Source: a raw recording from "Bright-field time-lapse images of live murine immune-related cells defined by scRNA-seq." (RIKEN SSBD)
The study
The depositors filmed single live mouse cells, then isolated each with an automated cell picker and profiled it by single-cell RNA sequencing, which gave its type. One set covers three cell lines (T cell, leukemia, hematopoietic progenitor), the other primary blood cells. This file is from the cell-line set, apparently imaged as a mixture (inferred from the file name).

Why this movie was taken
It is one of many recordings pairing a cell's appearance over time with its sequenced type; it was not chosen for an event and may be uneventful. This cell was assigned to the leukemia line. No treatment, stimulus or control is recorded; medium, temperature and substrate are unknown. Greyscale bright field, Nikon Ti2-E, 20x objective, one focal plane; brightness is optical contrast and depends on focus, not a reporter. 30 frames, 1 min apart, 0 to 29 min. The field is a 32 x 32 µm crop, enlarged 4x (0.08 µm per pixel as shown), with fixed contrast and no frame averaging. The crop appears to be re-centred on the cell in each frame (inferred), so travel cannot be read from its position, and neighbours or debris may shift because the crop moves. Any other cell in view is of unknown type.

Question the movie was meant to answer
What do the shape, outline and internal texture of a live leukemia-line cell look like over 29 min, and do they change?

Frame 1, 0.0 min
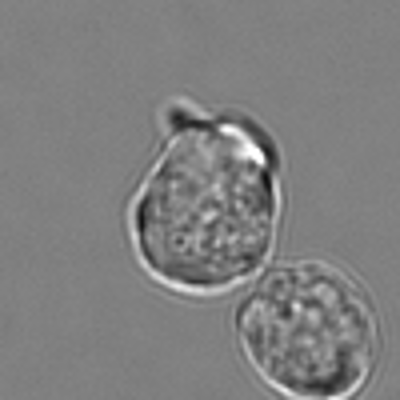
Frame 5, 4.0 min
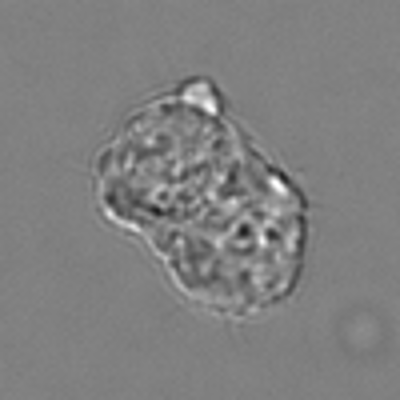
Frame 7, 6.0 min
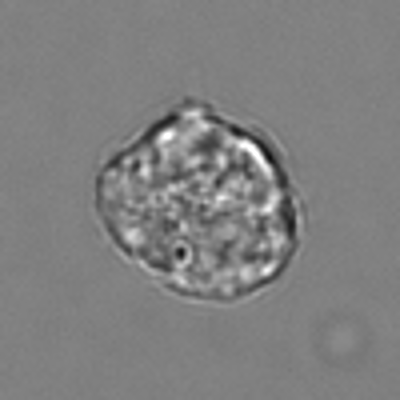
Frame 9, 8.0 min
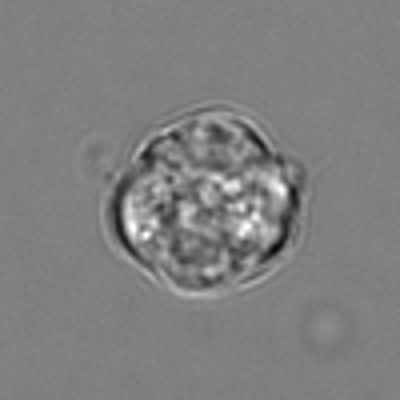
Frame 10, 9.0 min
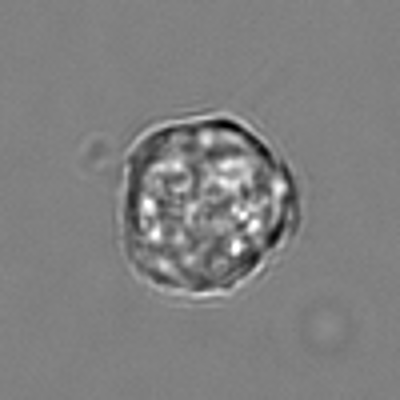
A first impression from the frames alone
Two closed outlines coalesce in minutes, possibly sister cells rejoining. Two bodies of nearly equal size meet at a narrow contact at 0 min. The contact then widens from that point, the seam is lost between 2 and 3 min, and the outline is nearly round by 6 min. It later covers about the area of a sphere with the volume of both, and the pair never visibly separates. Equal size, widening from one point, and a knob and cap at the pole away from the contact would suit sister cells whose narrow bridge regresses. Polar blebbing is known in late division. Cell fusion, early engulfment or a very tight doublet remain possible, and no earlier division or bridge is seen. It also matters for the dataset, because one sequenced label may describe two cells.

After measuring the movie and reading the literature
Two touching leukemia cells become one outline
In one mouse leukemia movie two touching bodies draw together into one rounded outline within about seven minutes and are not seen to part in the remaining 22, but the images cannot show whether their membranes joined or two intact cells are packed together.

What cannot be tested comes first: there is no membrane or nuclear label, no z-stack, no earlier footage and no transcriptome here, so membrane fusion cannot be told from close packing.

The event itself is real, once in one movie. Two closed bodies touch at the start. In frame 3, where both are in full view, they cover 122 and 126 um2. Their contact widens from 4.9 to 10.7 um over frames 1-4, and the outline is nearly round by frames 7-8. No separation is seen in the 26 frames from frame 5 on. The change is gradual and no frames are duplicated. The data are single, unaveraged frames, so averaging did not produce it, but one focal plane is a projection: bodies tilted over each other would lose their seam and look like one. The crop also hides what came before and around.

The first reader said the final area is that of a sphere holding both volumes. In frames 9-21 it is 0.68-0.69 of the pair's area at six settings, against 0.794 for such a sphere. This mildly favours overlap along the optical axis. But the sphere model is imperfect, since a dividing control cell covered 0.92-0.95 of its daughters' area.

I first took later re-expansion, rising texture and lobes as further signs of two stacked cells. Controls went against that. The merged body's area varies 1.18-fold and its texture 1.41-fold; in 2 of the 3 other leukemia movies single cells vary more in both, are notched more often, and show the same inverse link of area and texture. These features are withdrawn as evidence.

Seam contrast falls from 1.59 to 1.02, towards values of an open furrow in the plate15_2 division, where separated sisters stay at or above 1.5 in 22 of 23 frames. Yet it also reads 0.69 in frame 1, where the bodies are plainly separate. It cannot prove continuity.

Sister origin is untested. No division or bridge is seen, and the knob is not specific. The event repeats in 0 of 5 opened movies, only one of which could have shown it.

The nearest paper opened, PMC4416800, reports both outcomes in a Hodgkin line: 3.2% true rejoining through a regressing bridge, 0.8% only apparent fusion. What is left as new is one unresolved example in a mouse leukemia line. The record does not mention it.

My estimate: compact doublet 50%, sister rejoining 20%, engulfment 14%, unrelated fusion 12%, artefact or unseen exit 4%. For this one file, the sequenced label may describe material from two cells; whether the picker took both is unknown.

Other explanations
(a) Sister cells rejoining by bridge regression, about 20%. For: near-equal size in the one frame with both in full view, widening from one contact, seam contrast 1.02 at f4, a known route in a Hodgkin line. Against: no division or thin bridge seen; knobs also occur in 2 of 3 other leukemia movies without division; the f1 seam value shows the contrast test can mislead.
(b) Engulfment or cell-in-cell, about 14%. For: intermediate area, crescents at the rim in f11-12. Against: no complete inner outline or vacuole halo.
(c) Fusion of unrelated cells, about 12%. For: rounding, no separation, later behaviour like one amoeboid cell. Against: no fusogen recorded, no content mixing testable.
(d) Artefact or one cell leaving the focal plane unseen, about 4%. Against: gradual change, no duplicate frames, and area staying 1.34-1.58 times one cell. One plane and 1-min sampling cannot fully exclude it.

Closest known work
PMC4416800 (opened, passages) is nearest: in the Hodgkin line KMH2, 3.2% of cells followed through mitosis stayed joined by a thin bridge that regressed, giving a binucleate cell; a further 0.8% appeared to fuse but later rounded up as two cells. Same: suspension blood-tumour cells, transmitted light, contact broadening into one outline. Differs: human Hodgkin line, division seen, outcome resolved by long follow-up. Left as new: at most one unlabelled, unresolved example in a mouse leukemia line.
PMC5432067 (opened, passages): cites re-fusion of tethered sister cells as the origin of giant Hodgkin cells. Rengstl 2013, PMC3870723: not in the open collection, not read.
PMC11090133 (opened, passages): late furrow regression in human hepatocytes, labelled; different cell type.
PMC6721694 (opened, passages): cell fusion and cytokinesis failure after heat in adherent cancer lines; no heat recorded here.

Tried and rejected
Area as proof of one fused cell: rejected, 0.68-0.69 is not 0.794 and the sphere model itself fails on the control division. Re-expansion, texture rise and late lobes as evidence for a doublet: withdrawn after single-cell controls showed equal or larger swings in 2 of 3 other leukemia movies. Focus as the cause of texture: rim brightness does not track texture in the main movie (rho -0.01), which is only a crude focus proxy. Circle fits: best radii 4.5-6.4 um, no stable solution. Anchor spot for drift: readings move with the crop and several landed off the spot, so not used. Knob as polar blebbing: non-specific.

